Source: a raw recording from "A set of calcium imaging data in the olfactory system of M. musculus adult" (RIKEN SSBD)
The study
The authors use two-photon GCaMP imaging in living adult mice to compare activity during nasal airflow and during odors at several dilutions, in olfactory sensory neuron (OSN) cell bodies, their axon terminals in olfactory bulb glomeruli, and mitral/tufted cells.

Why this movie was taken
It is one trial of many (airflow rate 100, probably mL/min; field posterior2, trial 1); the same field was also recorded at rates 50, 200 and 300. It shows OSN axon terminals in glomeruli; the GCaMP variant is not recorded. Both panels show the same 509 x 509 µm field (1.99 µm per pixel). Left: fluorescence, gray, lightly smoothed. Right: dF/F against the mean of 0-9 s, blurred by 4 µm: black no change, red +12%, yellow +32%, white +60% or more, blue -10%, cyan -20%. There are 104 frames, 0.429 s apart, as a 3-frame running mean, from 0.0 to 44.2 s. Stimulus times are not recorded; onset near 13 s is only inferred from other sampled trials, and the end is unknown. There is no motion or bleaching correction, and the scan is too slow to resolve sniffs; fast flicker or banding may be aliasing.

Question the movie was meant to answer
Does nasal airflow at this rate change calcium in OSN terminals, and if so, in which glomeruli, when and in which direction?

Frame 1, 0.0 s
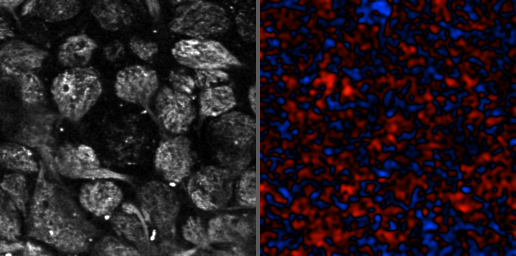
Each rounded, fibrous island is a glomerulus, where axons of olfactory sensory neurons (OSNs) end on the dendrites of mitral, tufted and periglomerular cells. From other work, the OSNs feeding one glomerulus generally express the same odorant receptor, so each island reports one receptor channel. GCaMP fills the axons, giving the glomeruli their tangled texture, and tapering strands beside some of them are probably axon fascicles entering. The dark surrounds probably hold unlabelled periglomerular cells, and the dark core in one large glomerulus may be a vessel or a cell body.

When spikes reach a terminal, calcium enters, drives glutamate release and brightens GCaMP. Airflow could raise this calcium because many OSNs are also mechanosensitive, or through traces of odor in the air. It could lower it if ongoing firing drops or if periglomerular GABA and dopamine suppress calcium entry presynaptically.

The terminals now appear to be at rest. Their resting fluorescence outlines the glomeruli, but small rises and falls are interspersed across terminals and gaps alike, as expected from noise. One dim glomerulus at the field's edge sits roughly 10% below its baseline mean, and the large cored one is slightly above; these may be spontaneous fluctuations, but a single frame cannot separate them from noise.

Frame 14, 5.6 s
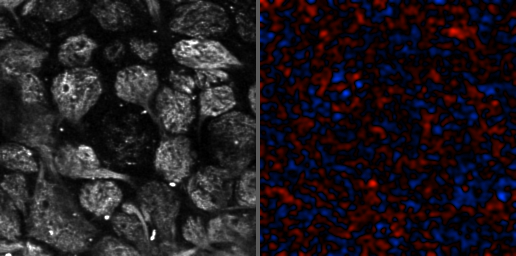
The OSN terminals stay at rest, with no sustained calcium change in any glomerulus. The two departures noted at the start do not last: the dim glomerulus at the field's edge returns to its baseline mean within about 2-4 s, and the large cored one loses its slight excess by about 2 s. Neither was the start of a response.

Two neighbouring glomeruli near the opposite edge sit a few percent above their mean at about 1 s and slightly below it by 5.6 s. Because these shifts loosely follow glomerular outlines, they may reflect slow, weak changes in ongoing OSN firing, which in other work is spontaneous and partly driven by breathing. Bleaching or slight tissue movement could produce the same shift, and it barely exceeds the noise.

The axon texture keeps its shape and position, so the tissue is stable. This interval therefore shows how much the terminals wander at rest, a few percent and up to about 10% locally, and an airflow response would have to exceed that and persist.

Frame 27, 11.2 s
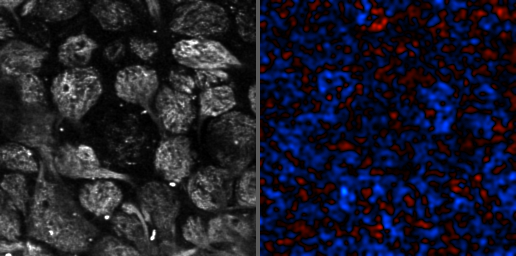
The OSN terminals remain mostly at rest, with no glomerulus brightening and staying bright, so nothing yet looks like an airflow response. The clearest change is a weak dip in one glomerulus of the central column, diagonally below the small pair and beyond one intervening glomerulus. It averages only 3-4%, locally about 7%, appears by 8.6 s on one side and is still there at 11.2 s. That outlasts the usual flicker but is within the earlier wander, and it precedes the inferred onset near 13 s. Its OSNs may fire slightly less, or periglomerular GABA and dopamine may reduce calcium entry into their terminals.

Another glomerulus, lower in the field, dims along both flanks at 9.4-10.3 s while its middle brightens slightly. OSNs sharing a receptor should change more uniformly, so noise or a slight shift in focal depth may explain this better. Sideways movement is unlikely, because the axon texture stays within about 0.1 µm of its baseline position. A brief brightening in part of the cored glomerulus at 10.3 s is gone by 11.2 s.

By 11.2 s a faint dimming of 1-4% is shared by most glomeruli, suggesting drift, bleaching or a small common fall in ongoing firing rather than a receptor-specific signal.

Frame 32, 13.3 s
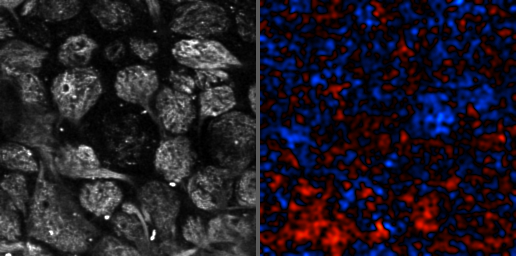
OSN terminals in at least two glomeruli now begin to take up calcium, the first change here that looks like a response. Between 12.9 and 13.3 s, GCaMP rises by about 5% on average, with patches near 10%, across the large, dim, triangular glomerulus and in a smaller dim one beyond the bright round glomerulus, which does not share the rise. A rise this small is within the earlier wander, but it fills both glomeruli while most others stay flat, which argues against a general brightness change. The timing fits the inferred stimulus onset, and repeat trials of this field start within a frame or so of the same moment, so mechanosensitive OSNs or trace odor may be driving it. One frame cannot yet show that it lasts, and the running mean blurs its exact start.

The dip in the central-column glomerulus has persisted, deepened slightly to about 5% and now covers much of it, making a genuine fall in terminal calcium more plausible than I suggested. A diffuse patch near the opposite edge also dims by about 4% from about 12 s. Both precede the rise, so airflow is an unlikely cause. Paired rises and falls beside the curved axon strand may reflect slight tissue movement, although the field as a whole has shifted by less than 0.1 µm.

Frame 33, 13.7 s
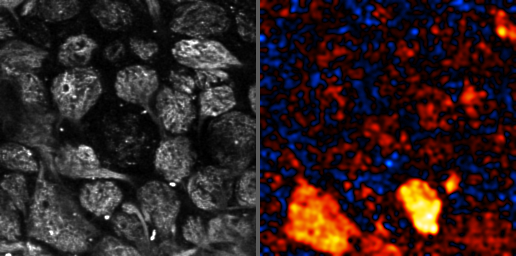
OSN terminals in the two glomeruli that began to rise now load strongly with calcium, confirming a response well above the resting wander. Within one frame, GCaMP reaches about 20% above baseline across the triangular glomerulus and about 35% in the smaller one, nearer 50% in its brightest part. The running mean dilutes a sudden onset, so the true rise is probably steeper. Each signal fills its glomerulus and stops at its border, as expected if many converging same-receptor axons fire together, while the bright round glomerulus between them stays near baseline. This favours receptor-specific drive, but does not separate airflow from trace odor, because in other work mechanosensitivity also differs among OSN types [PMC13116878].

A glomerulus at a far corner of the field rises about 15%, more in its brightest part, and several others rise weakly, perhaps as smaller or later responses. The central-column glomerulus has swung from its dip to about 5% above baseline, so the dip was not sustained suppression.

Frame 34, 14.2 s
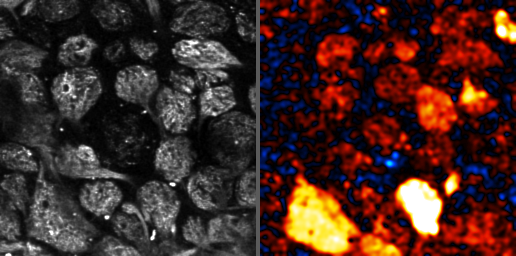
The response spreads from a few glomeruli to many, with graded strength. OSN terminals in the smaller of the first two responders now exceed 60% above baseline, off the top of the scale, and those in the triangular one reach about 40%. The far-corner glomerulus climbs to roughly 40-60%, one at the near edge to about 30%, and the central-column glomerulus to about 20% across its whole area. This makes its earlier dip look like a pre-stimulus fluctuation. Several others, including the small ones above it, gain about 10%. Gaps between glomeruli stay near or below baseline, so this is terminal calcium rather than a field-wide brightness change.

The weaker glomeruli may seem later only because slow rises clear the noise later. Broad but unequal recruitment would fit mechanosensitivity varying among OSN types, though trace odor could produce it too. Beside the central-column glomerulus, only part of a neighbour brightens strongly, perhaps a separate overlapping glomerulus. The bright round one still barely responds, and no clear suppression appears.

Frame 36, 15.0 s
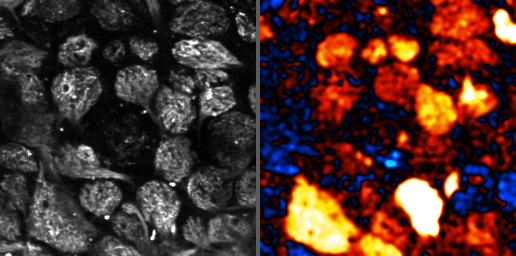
OSN terminals reach their peaks at different times. The triangular glomerulus already tops out near 47% at 14.6 s and eases to about 43% by 15.0 s, while weaker ones catch up. The small pair climbs from roughly 7-12% at 14.2 s to 25-33%, and the central-column glomerulus levels off near 27%. The strongest responder is off the colour scale, but its raw fluorescence is still rising. The pair's rise is steep enough to suggest a genuinely slower build-up, not just a late escape from noise. Their OSNs may be less sensitive or take longer to be reached within the nose. Continued input over breaths would produce such a ramp, as would GCaMP accumulation.

Dimming now begins in one round glomerulus at the field's edge, about 7%, and in a glomerulus at the opposite edge beside a hazy, axon-rich patch, about 4%. This is the first candidate suppression, perhaps from reduced ongoing firing or GABA and dopamine acting presynaptically. The very dim central glomerulus is losing a faint rise of about 3%. It was small, but repeat trials show the same brief rise at this moment, so it was probably a weak response rather than noise.

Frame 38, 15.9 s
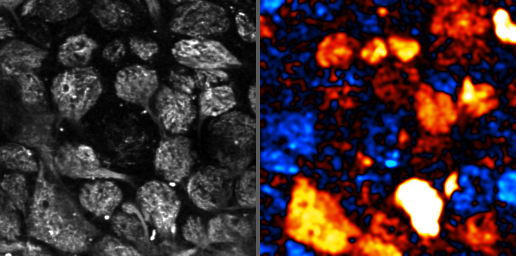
The OSN response is no longer growing everywhere, and glomeruli now diverge. GCaMP in the triangular glomerulus slips from about 43% to 28%, in the central-column glomerulus from about 27% to 18%, and the cored glomerulus loses most of its weak rise. The small pair holds near 30%, so its later build-up is also outlasting its neighbours' peaks. The strongest responder stays off the colour scale, but its raw fluorescence has already lost almost a tenth of its gain. The early fall could reflect OSN adaptation, presynaptic inhibition by GABA and dopamine, or weaker input between breaths; the slow scan cannot separate these.

Calcium is also falling below baseline in several places. The round edge glomerulus reaches about -14%, a corner glomerulus and one cut by the edge beside the triangular one about -10 to -13%, and the hazy patch on the opposite side about -8%. The edge glomerulus touching that patch is about 7% low. These dips start within about 2 s of the rises and stop at glomerular borders next to unchanged or rising neighbours, so suppression is more plausible than a uniform change in focus, although blood volume could still contribute locally.

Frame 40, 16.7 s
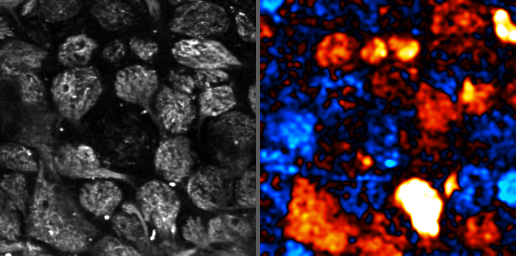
Terminal calcium is now falling in most responding glomeruli, at different rates. GCaMP in the triangular glomerulus drops from about 28% to 16%, and in the central-column glomerulus from about 18% to 11%. The small pair loses little, still near 25-30%, so its later build-up also fades later. The strongest responder remains off the colour scale, yet its raw fluorescence shows it has lost about a fifth of its gain, and the far-corner responder about a third. A decline lasting over a second probably means OSN input is weakening, through adaptation, presynaptic inhibition or reduced airflow, with slow GCaMP decay contributing. In other work, lasting odor habituation in glomeruli arose mainly in the OSNs' periphery rather than at their terminals [PMC4585128].

Meanwhile lowered calcium deepens where it began: about -18% in the round edge glomerulus, -13 to -17% in the two clipped glomeruli at the field's margin, and about -9% in the edge glomerulus beside the hazy patch, which itself reaches -12%. The bright round, cored and large dim glomeruli dip only 3-4%. Because each place sinks at its own depth beside responders that are still bright, a single shared optical drop is a poor explanation, though it could account for the smallest dips.

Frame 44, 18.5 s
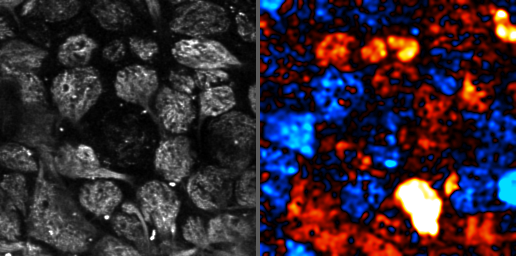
OSN terminals in the widely responding glomeruli keep clearing calcium, while a few stay active. GCaMP in the triangular glomerulus falls from about 16% to 8%, most persistently along one flank, and the central-column glomerulus to about 6%. The small pair still holds about 20-30%. Since all presumably carry the same sensor, slow GCaMP decay alone cannot explain this difference; the pair's OSNs are probably still firing, or their terminals are less inhibited or clear calcium more slowly. The strongest responder is still off the colour scale, but raw fluorescence puts its gain at about two thirds of the peak, so it too is declining.

Suppression looks credible in the round glomerulus at the field's edge, whose terminals sink to nearly 20% below baseline, filling it to its border. Reduced ongoing firing or presynaptic inhibition could cause this. In other work OSNs show basal activity that can be lowered as well as raised [PMC13116878]. The cored glomerulus sinks to about -6%, the hazy patch to about -15%, and the edge glomerulus touching it stays about 7% low. The very dim central glomerulus is only 3% low, so the drop is not uniform, but local blood-volume shifts could still contribute.

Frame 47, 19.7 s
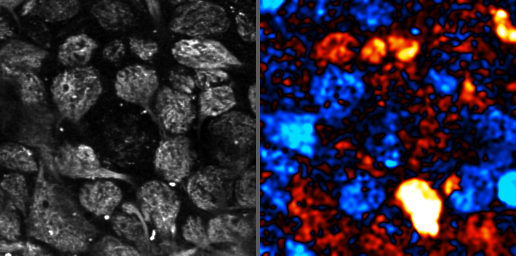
OSN terminals now show a clearer split: excitation fades while lowered calcium settles into particular glomeruli. GCaMP in the bright round glomerulus, previously patchy, falls to about -9% across most of its area. Beside it the triangular glomerulus stays slightly positive, slipping to about 4%. The cored glomerulus fills in near -8%, the round edge one sits at the scale's floor, and the edge glomerulus beside the hazy patch holds near -8%.

Dimming that follows glomerular borders and builds over seconds favours real suppression, probably less OSN firing or GABA and dopamine limiting calcium entry. The hazy patch also reaches about -17%. Its dimming has sharp, straight margins and matches a clumpy texture in the fluorescence, so it is probably a glomerulus lying slightly out of focus rather than non-glomerular tissue. Delayed vessel dilation absorbing light remains possible, but would be a less natural cause of such borders.

The small pair eases only to roughly 23-28%, so its OSNs are probably still driven. The strongest responder slips below the ceiling at one end; its raw fluorescence is down to a little under 60% of its peak gain, and its decline is slowing toward a plateau.

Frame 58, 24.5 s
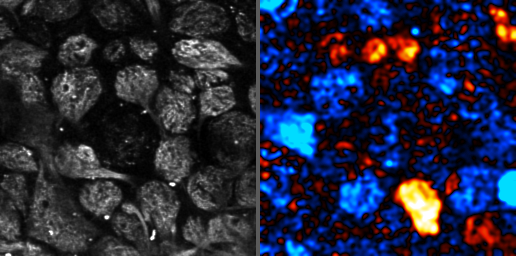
After several seconds of slow fading, the OSN terminals that are still active drop together, as they would if their input weakened or ended. The strongest responder holds a plateau near half its peak gain until about 23.2 s, losing only about 3% of that peak per second. It then falls several times faster, passing below the colour ceiling to about 45% on average by 24.5 s. The far-corner responder breaks from its own plateau at the same time, to about 20%, and the last weak excess in the triangular and central-column glomeruli vanishes within the same second. Adaptation or presynaptic inhibition would not obviously strike different receptor channels together, so a shared change such as the end of airflow is likelier. Repeat trials at this rate break at the same moment, about 10 s after the onset. The small pair, still near 20%, eases more gradually.

The lowered calcium persists: the bright round glomerulus near -12%, the cored one near -8%, the round edge one at the scale's floor and the hazy patch near -18%. One exception is the edge glomerulus touching that patch. It had stayed about 7-8% low since 16-17 s, and now lifts back to about baseline, the first suppressed channel to change after the shared drop.

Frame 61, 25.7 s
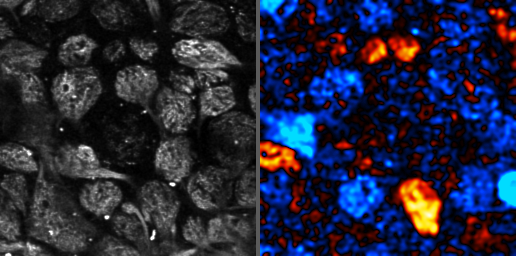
OSN terminals in the edge glomerulus beside the hazy patch now swing from suppressed to active while the earlier responders keep fading. GCaMP there was about 7-8% low from roughly 16 to 22 s, returned to baseline by 24.5 s, and climbs to about 18% by 25.7 s, with patches near 30%, filling the glomerulus except for a small spot. A sudden jump would be smeared into such a ramp by the running mean. The patch touching it stays near -18% and the axon texture does not shift, so focus, movement or blood volume explain this poorly.

Because the rise follows a period of lowered calcium and begins within about a second of the shared drop near 24 s, it looks like an offset response. These OSNs may rebound when inhibition lifts, or be activated as airflow stops or the air in the nose changes. A glomerulus cut by the field's edge beside the triangular one also lifts, from about -15% to -6%, so the release is not confined to one channel.

The strongest responder slips to roughly 28%, the far-corner one to about 10%, and the small pair only to 17-18%. The other suppressed glomeruli hold steady, so recovery from suppression has its own pace in each channel.

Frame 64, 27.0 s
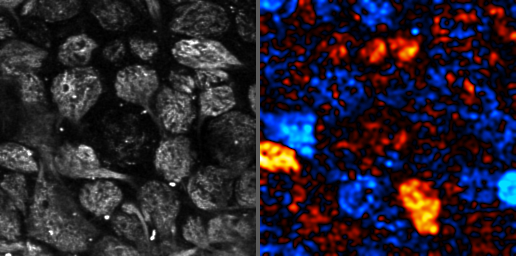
The OSN terminals in the late-responding edge glomerulus keep loading with calcium, more slowly now. GCaMP there climbs from about 18% to 28% by 26.6 s and 31% by 27.0 s, also filling the spot that lagged. The whole glomerulus takes part and the signal has lasted more than a second, so this is a real delayed activation, probably of one receptor population. Its position just after the shared drop supports an offset response, though the trigger is not recorded.

Meanwhile the lowered calcium begins to ease, two to three seconds after that drop. The bright round glomerulus recovers from about -12% to -7%, mainly in its middle, its round neighbour near the opposite edge to about -2%, the cored one to about -3%, the hazy patch to about -14%, and the round edge one just leaves the scale's floor at -18%. The very dim central glomerulus edges 2% above baseline. OSN firing or presynaptic release is probably recovering once the input has gone. The different speeds argue against a single return of focus or blood volume, but a small shared part cannot be excluded.

The strongest responder slips to roughly 22% and the far-corner one to about 5%, while the small pair holds near 14-18%, still the slowest to decline.

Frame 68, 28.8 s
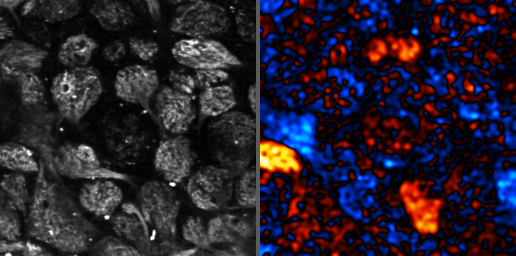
The OSN terminals are settling back toward rest from both sides, except in the late-responding edge glomerulus. Its GCaMP reaches about 35% by 27.9 s and stays there, so the activation has lasted more than three seconds. That is long for one brief burst and suggests continued firing, though slow calcium clearance could extend it. The small glomerulus cut by the edge beside the triangular one, suppressed until about 25 s, now also passes to about 5% above baseline, a weaker version of the same reversal.

The strongest responder keeps losing calcium, from about 22% to 14%. Its loss is uneven: one shoulder at the end facing the central column falls almost to baseline, while the opposite end stays near 20%. Same-receptor axons should fade together, so local differences in presynaptic inhibition or calcium clearance, or an adjoining glomerulus, may contribute. The small pair slips to about 12-16%.

The round edge glomerulus recovers to about -11%, the hazy patch to about -12%, and the bright round one to about -5%; the cored one is nearly back to baseline. Suppression is lifting in all of them after the earlier shared fall in excitation, as expected if the same stimulus had held both.

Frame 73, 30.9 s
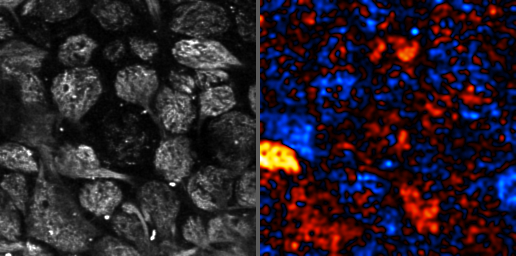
OSN terminals in the triangular glomerulus regain a little calcium while the two longest-lasting early responses keep fading. After touching baseline at about 24.5-25.7 s, GCaMP there creeps up to about 5%, patchily and far below the first response. A similar small second rise follows the shared drop in most repeat trials, so these OSNs may fire weakly again, or presynaptic inhibition may be easing. Opposite-signed bands line the tapering axon strand nearby, as slight movement would produce. However, the field shifted by only about 0.3 µm, mostly around 16-18 s, and hardly at all since, so movement does not readily explain a rise now.

The strongest responder falls from about 14% to 8%, and the small pair finally declines too, to about 7% and 12%. The late-responding edge glomerulus holds near 35%, now about five seconds after it began, so sustained input is likelier than one brief burst.

The bright round glomerulus recovers in its lower part, but its upper part, still about 5% low, adjoins the strand and may be movement. The cored one stays patchily about 3% low, while the hazy patch and the round edge glomerulus continue to recover, to about -8 to -9%.

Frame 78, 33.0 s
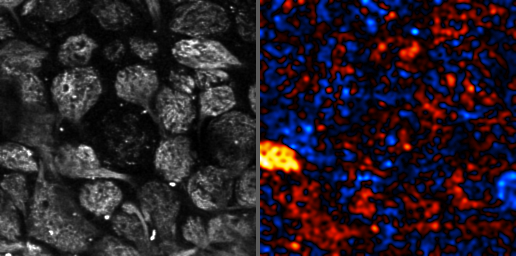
The OSN terminals that answered the stimulus first are now almost back at rest, while one receptor channel stays active. In the strongest responder, GCaMP falls from about 8% to scattered patches averaging 3%, and the farther member of the small pair keeps only about 8%. The late-responding edge glomerulus holds near 34-36% over its whole area, over seven seconds after it began. Its OSNs are probably still being driven, since faster decays elsewhere make slow GCaMP clearance an unlikely full explanation. The clipped edge glomerulus beside the triangular one, previously suppressed, reaches about 10% above baseline, so a weaker late rise is present in a second channel.

The triangular glomerulus keeps its weak, patchy rise of 4-5% without growing. The bright round one, once about 12% low, overshoots to about +7% in its middle by 32.6 s. Its OSNs may be firing more or be less inhibited, although the change is small and the opposite-signed bands along the nearby strand persist.

The hazy patch recovers to about -5% and the cored glomerulus to about -2%, while the round edge glomerulus stays near -9%. The channels therefore leave suppression at different speeds, as local suppression would allow.

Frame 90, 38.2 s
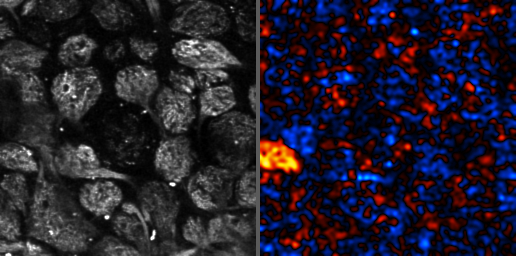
Most OSN terminals return to rest, and the one channel still clearly active begins to wane. GCaMP in the late-responding edge glomerulus eases from about 34-36% to 31-32% by 33.5-36 s, then to about 24% by 38.2 s, a loss of roughly a third across the whole glomerulus. It has stayed raised for over twelve seconds and has outlived every early response, which argues against ordinary slow GCaMP decay. Its OSNs are probably still firing but adapting, losing drive or coming under growing presynaptic inhibition.

The weak second rise in the triangular glomerulus lingers patchily to about 36-37 s, then fades to about 1%, and the bright round one loses its brief gain by about 35 s. The bands along the nearby strand persist throughout, so a lasting tissue shift alone does not explain either rise; weak spontaneous firing or small focus changes could.

The round edge glomerulus recovers from about -9% to -4%, as expected if suppression is lifting. The hazy patch stays near -5%. The small pair keeps only patchy traces.

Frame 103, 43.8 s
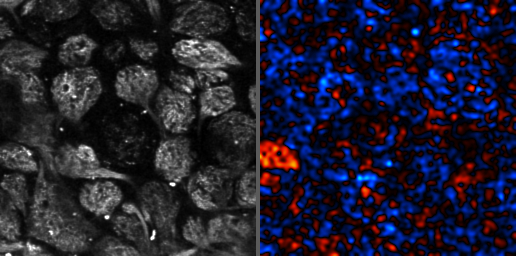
The OSN terminals in the late-responding edge glomerulus keep clearing calcium, continuing the decline that set in by about 36-37 s. GCaMP there falls from about 24% to 20% by 39.9 s, 17-18% by 42 s and 13% by 43.8 s, with the loss spread over the whole glomerulus. Its OSNs are probably firing less, or presynaptic inhibition is growing; the gradual fall suggests waning drive rather than an abrupt stop, though slow GCaMP decay would soften either. Part of an adjoining glomerulus creeps up to about 8% as this one falls, a faint change that may be weak firing or drift.

The hazy patch beside it stays within about 5% of baseline, so this decline does not follow it. From about 42 s the cored glomerulus dims again by about 5% along its upper rim, while spots near its centre stay slightly raised. This mixed pattern, with faint dimming in neighbouring tissue, is within the resting wander and suggests noise or focus drift more than renewed suppression.

The early responders stay near rest, so their calcium rises were transient and reversible. Without recorded stimulus times, airflow remains a plausible but unproven cause.

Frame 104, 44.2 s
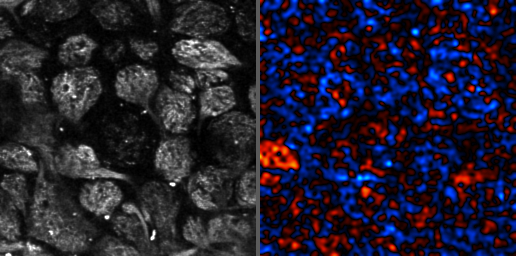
The OSN terminals barely change in this last interval. GCaMP in the late-responding edge glomerulus stays about 12% above baseline, so its terminals have not finished clearing calcium when the recording ends. The early responders remain near rest. On the opposite side, the upper part of one glomerulus is slightly raised, peaking near 10-14%, and looks a little fuller than at 43.8 s. Its OSNs could be starting to fire, but the rise covers only part of the glomerulus and is no larger than noise peaks elsewhere, so focus drift or noise explains it equally well. Adjacent frames also share raw data through the running mean, so their similarity is weak evidence of stability.

Across the trial, calcium rose in a subset of glomeruli from about 13.3 s, fell in others within about two seconds, and the remaining excitation broke together near 24 s. One of the suppressed channels then turned active and stayed so for many seconds. That fits a stimulus of about 10 s acting differently on different receptor channels. Airflow sensitivity differing among OSN types could produce it, but trace odor leaves the cause open.

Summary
OSNs sharing a receptor converge on a glomerulus, where spikes admit calcium into their terminals and drive glutamate release; GCaMP reports that calcium. Until about 12.9 s the terminals stayed near rest, apart from weak local wander. Calcium then rose in the large triangular glomerulus and a smaller dim one, and by 14.2 s many glomeruli had joined with unequal strength, the smaller one exceeding 60%. The triangular glomerulus peaked near 47% at 14.6 s, then faded within seconds. The strongest responder peaked at about 15 s, sank to a plateau near half its gain, and broke downward from about 23.6 s together with the far-corner responder and the last traces in others. The small pair faded slowly past 30 s. From about 15-16 s calcium fell in the round edge glomerulus, in a hazy patch that is probably an out-of-focus glomerulus, and in several others, then recovered after about 25-27 s. One edge glomerulus, about 8% low during this period, reversed after the shared break, reached about 35% by 28 s, waned from about 33-37 s and was still about 12% high at the end. Adaptation, presynaptic inhibition and changing input could all shape these time courses, but the movie cannot separate them.

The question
Yes for a stimulus-locked change, not yet for airflow as its cause. The 14.2 s frame shows increases in the triangular glomerulus, the strongest responder, the far-corner and central-column glomeruli, and weaker ones elsewhere. The 19.7 s frame shows decreases in the round edge, bright round and cored glomeruli and in the edge glomerulus that later reverses; 28.8 s shows its late rise. Rises begin near 13.3 s and a shared drop comes near 24 s, as a stimulus of about 10 s would produce. Three more trials at this rate repeat the same rises, dips, drop and late reversal at nearly the same times, and single trials at 50 and 300 share most of the map. Repetition makes noise, chance spontaneous firing and random drift unlikely for the large dips as well as the rises. The smallest dips could still include blood volume or focus. Other work finds airflow responses in about half of glomeruli, varying with receptor type [PMC13116878]. Without recorded stimulus times, a no-flow trial or an odor-free control, trace odor in the stream cannot be excluded.

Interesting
1. One edge glomerulus goes from suppressed to active about a second after the shared drop and stays raised for over 18 s. It does so in the repeats, weakest in the single trial at 300, so an offset response is likelier than spontaneous firing. Deeper suppression did not bring a larger reversal, which argues against a simple rebound. I am confident of the event, not its mechanism. Varying the stimulus duration, with no-flow controls, would test this.

2. Response size and duration separate: the triangular glomerulus rises more but fades within seconds, while the weaker small pair outlasts it. In single trials, higher flow made the pair larger but the triangular response smaller. OSN adaptation, which in other work is largely peripheral for odors [PMC4585128], or presynaptic inhibition may differ by receptor channel. I am fairly confident of the kinetics, less of the flow effect. Blocking GABA-B and D2 receptors, and imaging OSN cell bodies, could separate the causes.

3. The cored glomerulus rises weakly, then sinks about 8% below baseline, as if excitation were followed by delayed suppression. Repeats show the same sign but only 2-7%. Confidence is moderate, since blood volume or focus may contribute. Motion-corrected imaging with a calcium-insensitive marker, plus receptor blockers, would test it.

